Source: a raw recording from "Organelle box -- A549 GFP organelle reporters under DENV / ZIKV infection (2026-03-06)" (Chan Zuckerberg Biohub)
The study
Live A549 human lung adenocarcinoma cells, each well carrying one GFP-tagged organelle marker, were imaged in 3D every 6 hours on a spinning-disk confocal, either uninfected (two replicate wells) or infected with Dengue or Zika virus.

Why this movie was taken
It is one field of many in a systematic collection, not chosen for what it shows. It is an uninfected control (well B2); companion fields show uninfected, Dengue and Zika wells with the same marker and display settings. Left: GFP-tagged TOMM70, marking the mitochondrial outer membrane, as the archive's maximum projection, which may not span the cells' whole depth; gamma 0.7, fixed contrast, bright parts can saturate. Right: label-free phase reconstructed from brightfield, one plane. The machine-predicted nucleus and membrane channels are not shown, and no channel reports infection. Scale 0.353 µm per pixel. Only 4 frames, at 0, 6, 12 and 18 h after the first frame; filming began a few hours after virus was added to the infected wells. Cells can move, divide or detach unseen between frames. No correction for bleaching, drift or focus was added. Fields of one well may overlap and are not independent replicates.

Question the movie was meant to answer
Without virus, what do the mitochondrial signal and the cells look like over 18 h, and does anything change, as a baseline for the infected wells?

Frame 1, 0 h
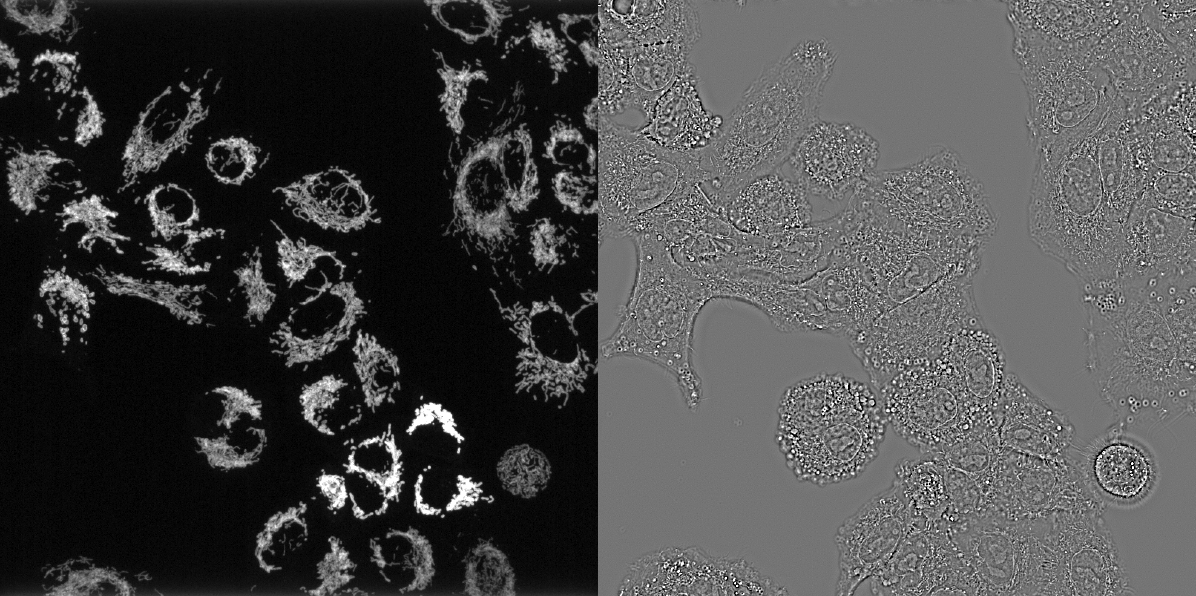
These are A549 lung epithelial cells whose mitochondria are outlined by TOMM70, an outer-membrane receptor that helps import proteins made in the cytosol. Mitochondria make ATP and take part in antiviral signalling, for which TOM70 is a docking site of the adaptor MAVS [PMC7583919]. The balance of fusion and fission, together with transport along microtubules, sets their shape and position. In other work dengue virus impaired mitochondrial fusion in A549 cells [PMC4696832] and Zika virus fragmented mitochondria in neural cells [PMC7785723], so this uninfected well asks how much mitochondria and cells vary without virus.

At the start, the cells form spread, contacting islands with open substrate between them, and most look healthy. Their mitochondria gather around dark nuclei, some as complete rings and others as one-sided caps, with tubules reaching into the thinner periphery. Most networks are tubular, but a cell at the free edge of the left island already holds short, swollen-looking mitochondria with ring-like outlines, possibly from local stress or fission. A tight cluster of cells is far brighter, even saturated, which probably reflects uneven tagged-protein expression more than extra mitochondria. One small cell at its margin is compact and granular, with no clear nucleus, so it may be stressed. One isolated cell has rounded up to about 19 µm, with mitochondria dispersed throughout it; it is probably in mitosis, although detachment or early death is possible. A granule-rich patch beside the central island remains attached; its two mitochondrial caps probably serve two nuclei, in one cell or two pressed together. Such diversity therefore exists without infection.

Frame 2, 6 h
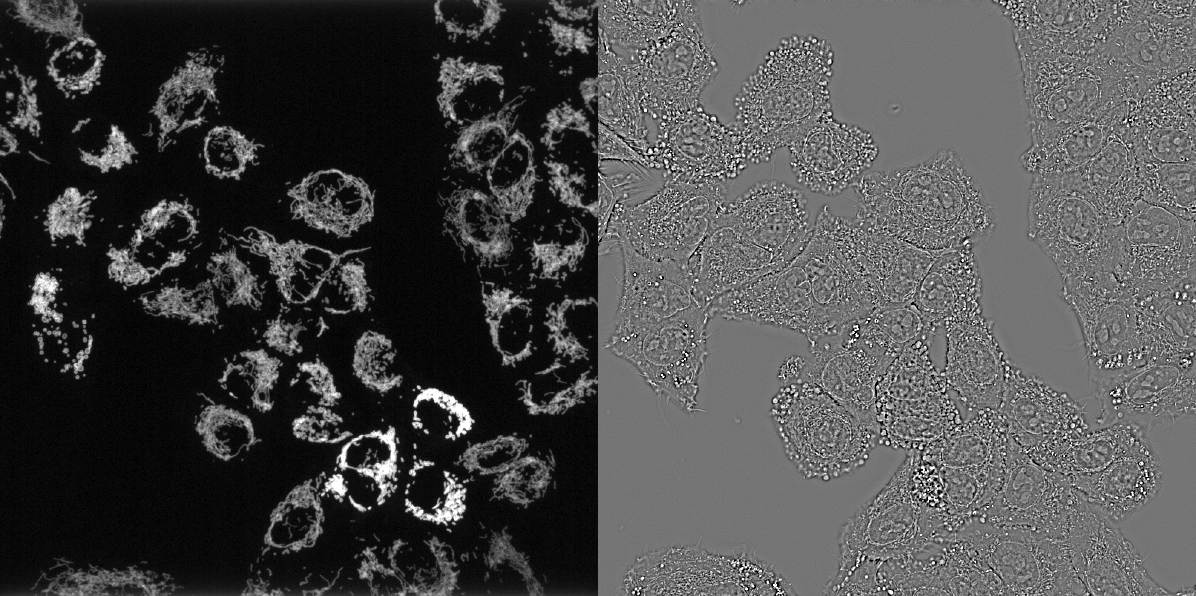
Without virus, the cells kept dividing, moving and remodelling their mitochondria. The isolated round cell has been replaced by two flattened neighbours joined to the island edge, both with tubular mitochondria around their nuclei. This supports the mitosis reading: they are probably its daughters, though the split fell between frames. In other work mitochondria fragmented for mitosis elongate again during telophase and cytokinesis [PMC8595210].

At the left free edge, two smaller nuclei now lie where one large nucleus lay at 0 h, so that cell may have divided, become binucleate or gained a neighbour. Separate hollow spheres, roughly 1 to 2 µm across, surround the outer nucleus, while a dense clump sits beside the inner one; the region stays attached and spread. Fission with swelling is a plausible cause, but TOMM70 does not measure function. Most neighbours remain tubular, so this is not a well-wide response.

The compact cell at the margin of the bright cluster is probably beginning to die. Its mitochondria have collapsed into a denser clump and coarse granules fill it, with no nuclear outline; its bright neighbours keep clear nuclei.

The granule-rich patch now touches the central island. Its tubules encircle one nucleus, across a border from a neighbour, so the two caps at 0 h may have belonged to two cells. More phase-dense granules line several cells, probably lipid droplets or vesicles, although focus may contribute. The other bright cells remain bright, consistent with stable differences in expression.

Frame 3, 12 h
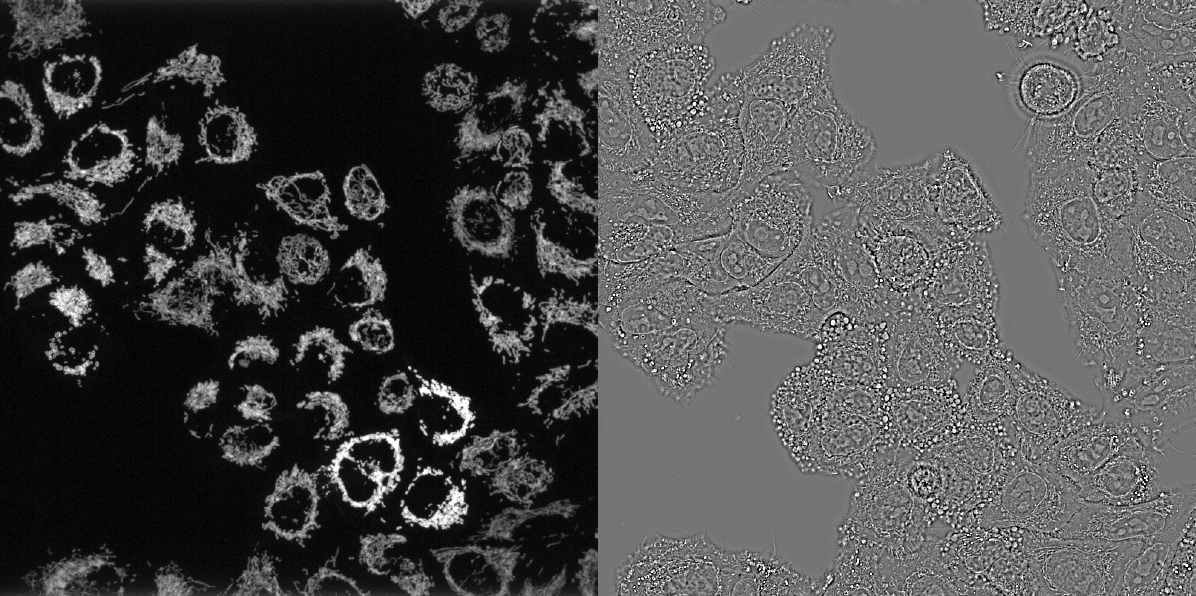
The uninfected culture keeps cycling and closing ranks. A cell at the edge of the right island has rounded up on thin retraction fibres, with mitochondria dispersed through it, the likely mitotic look seen at 0 h. Above it, two neighbours are blebbing around compact mitochondrial masses; they could be daughters finishing division or cells beginning to die. Deeper in the same island, two small rounded cells sit face to face, their tubules wound into matching balls on either side of a narrow gap. This is the clearest division so far: they look like sisters at or just after cytokinesis. A further cell, inside the central island, has drawn its tubules into a ball and shows no clear nuclear outline, so it is probably rounding for division. The gap within the upper left island has narrowed, and open substrate has fallen to about 19% of the field, from 29% at 0 h.

Loss runs alongside division. The compact bright cell that was condensing at 6 h is now a small, round granular body with only faint mitochondrial specks, so it has probably died, although no death marker was used.

The left-edge region still holds hollow, spherical mitochondria around its outer nucleus and remains attached, so this altered state has persisted for six hours without visible death there. The nearby clump now resolves into short tubules and rings beside the second nucleus. Elsewhere tubules are only slightly shorter on average than at 6 h, too small a change to call a shift toward fission. The other bright cells remain the brightest.

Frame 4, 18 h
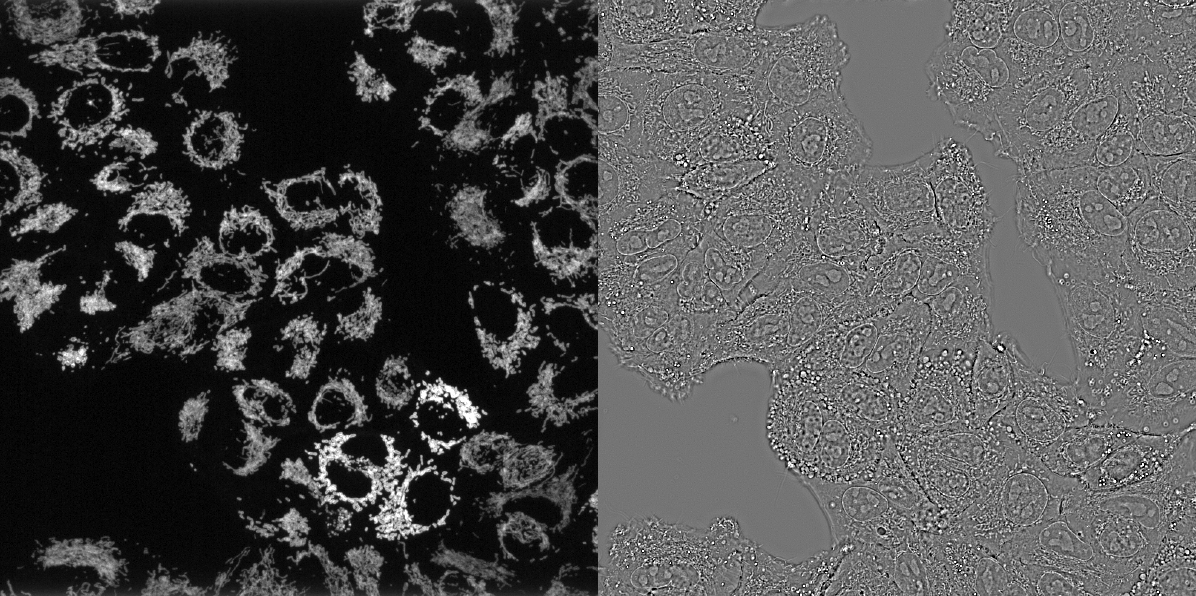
The uninfected cells finished their divisions and kept filling open substrate. The round cell at the right island's edge is gone, and flattened cells with clear nuclei and ordinary mitochondrial caps occupy that area. The blebbing pair above it has given way to spread cells with two similar nuclei side by side, which favours late division over death, although their identity is not certain across six hours. The facing pair deeper in that island has opened into two neighbours, each with a clear nucleus and a cap of mitochondria, as expected of daughters entering interphase. In the central island, the ball of tubules has been replaced by mitochondrial caps around two adjacent nuclei, probably in two daughters. Spreading, migration and added cells have reduced open substrate to about 12% of the field, from 19% six hours earlier.

The round granular body beside the bright cluster is no longer there. A patch of dim mitochondrial specks and granules nearby may be its remains, perhaps taken up by a neighbour, but the link is uncertain.

At the left free edge, the hollow mitochondria no longer ring a nucleus; swollen-looking ones now sit in a compact cluster beside closely packed nuclei, while the cells there stay attached. If this is the same cell, its altered state has lasted all 18 hours. Elsewhere, short and long tubules still coexist, with little change in average length, so fragmentation has not become well-wide. The brightest cells are still the brightest, but they have spread and fewer of their mitochondria saturate. Isolated fragmentation, perinuclear clustering, rounding and an occasional death therefore cannot, alone, indicate infection.

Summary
A549 mitochondria form a network that fusion, fission and microtubule transport continually reshape; TOMM70 outlines its outer membrane. Throughout the 18 h, most cells stayed attached and kept tubules gathered around the nucleus. At 0 h, a round cell held dispersed mitochondria; by 6 h, two flattened neighbours occupied its place, so it had probably divided. At 12 h, one cell had rounded up on retraction fibres, another had a ball of tubules, a pair was blebbing, and two small rounded cells faced each other with matching mitochondrial balls, the look of sisters at cytokinesis. By 18 h, spread cells with clear nuclei filled those areas. Division is the likeliest explanation, though no split was caught mid-course. One compact bright cell went the other way: it condensed by 6 h, was a granular body with almost no mitochondrial signal at 12 h, and had gone by 18 h, so it probably died. Spreading, movement and probable division cut open substrate from about 29% to 12% of the field. At the left free edge, short, ring-like mitochondria at 0 h had become hollow spheres by 6 h, when two nuclei lay where one had been; spheres persisted at 12 h and a compact cluster remained at 18 h, without visible death there. A few cells stayed the brightest throughout, probably from high tagged-protein expression.

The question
The movie answers it partly. Without virus, the mitochondrial signal stayed mostly perinuclear and tubular in all four frames, with no culture-wide collapse, fragmentation or change in typical brightness. Average tubule length fell only slightly (about 3.6 to 3.3 µm of tubule per free end), within the spread of two other uninfected fields (3.2 to 3.7 µm). The same measure fell from 3.3 to 2.4 µm in one Zika-well field but stayed at 3.5 µm or above in one Dengue-well field, so it can detect fragmentation, though it cannot say which cells were infected. The cells did change: they rounded and respread, at least one probably died (6 to 12 h), and their islands became more crowded. One edge region held swollen, fragmented mitochondria. Infected wells must therefore be judged by how many cells change, with density matched. One main field, six-hour gaps and saturated cells cannot establish rates, function or well-to-well variation.

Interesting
First, the edge region's hollow mitochondria (6 and 12 h) could mean swelling with fission after lost membrane potential, calcium stress, oxidative stress or light damage. In other cells, oxidative stress makes spherical mitochondria that are hyperpolarised and precede caspase activation [PMC5320486], so shape alone does not reveal potential. The altered shape is clear, its cause unknown, and the cell's identity at 18 h uncertain. Faster imaging with a potential dye and matrix marker, at varied light dose, would test this.

Second, the brightest cells hold thick, clumped or beaded mitochondria, and the cell that probably died came from this cluster. Excess tagged TOMM70 might alter shape or burden the cell, but saturation could thicken mitochondria artificially. By 18 h saturation had roughly halved and short, beaded units were resolved, so saturation is not the whole explanation; confidence is still low with so few cells. Shorter exposure, sorting by expression and an untagged mitochondrial dye would separate these.

Third, phase-dense granules became more frequent per cell area up to 12 h, then fell by 18 h; two other uninfected fields also ended lower than they began. They could be lipid droplets or vesicles whose turnover follows feeding or crowding. Confidence is low to moderate because the phase image is one plane, and cells flatten and move. A neutral-lipid dye, a lysosomal marker and 3D imaging at controlled density and nutrient supply would identify them.

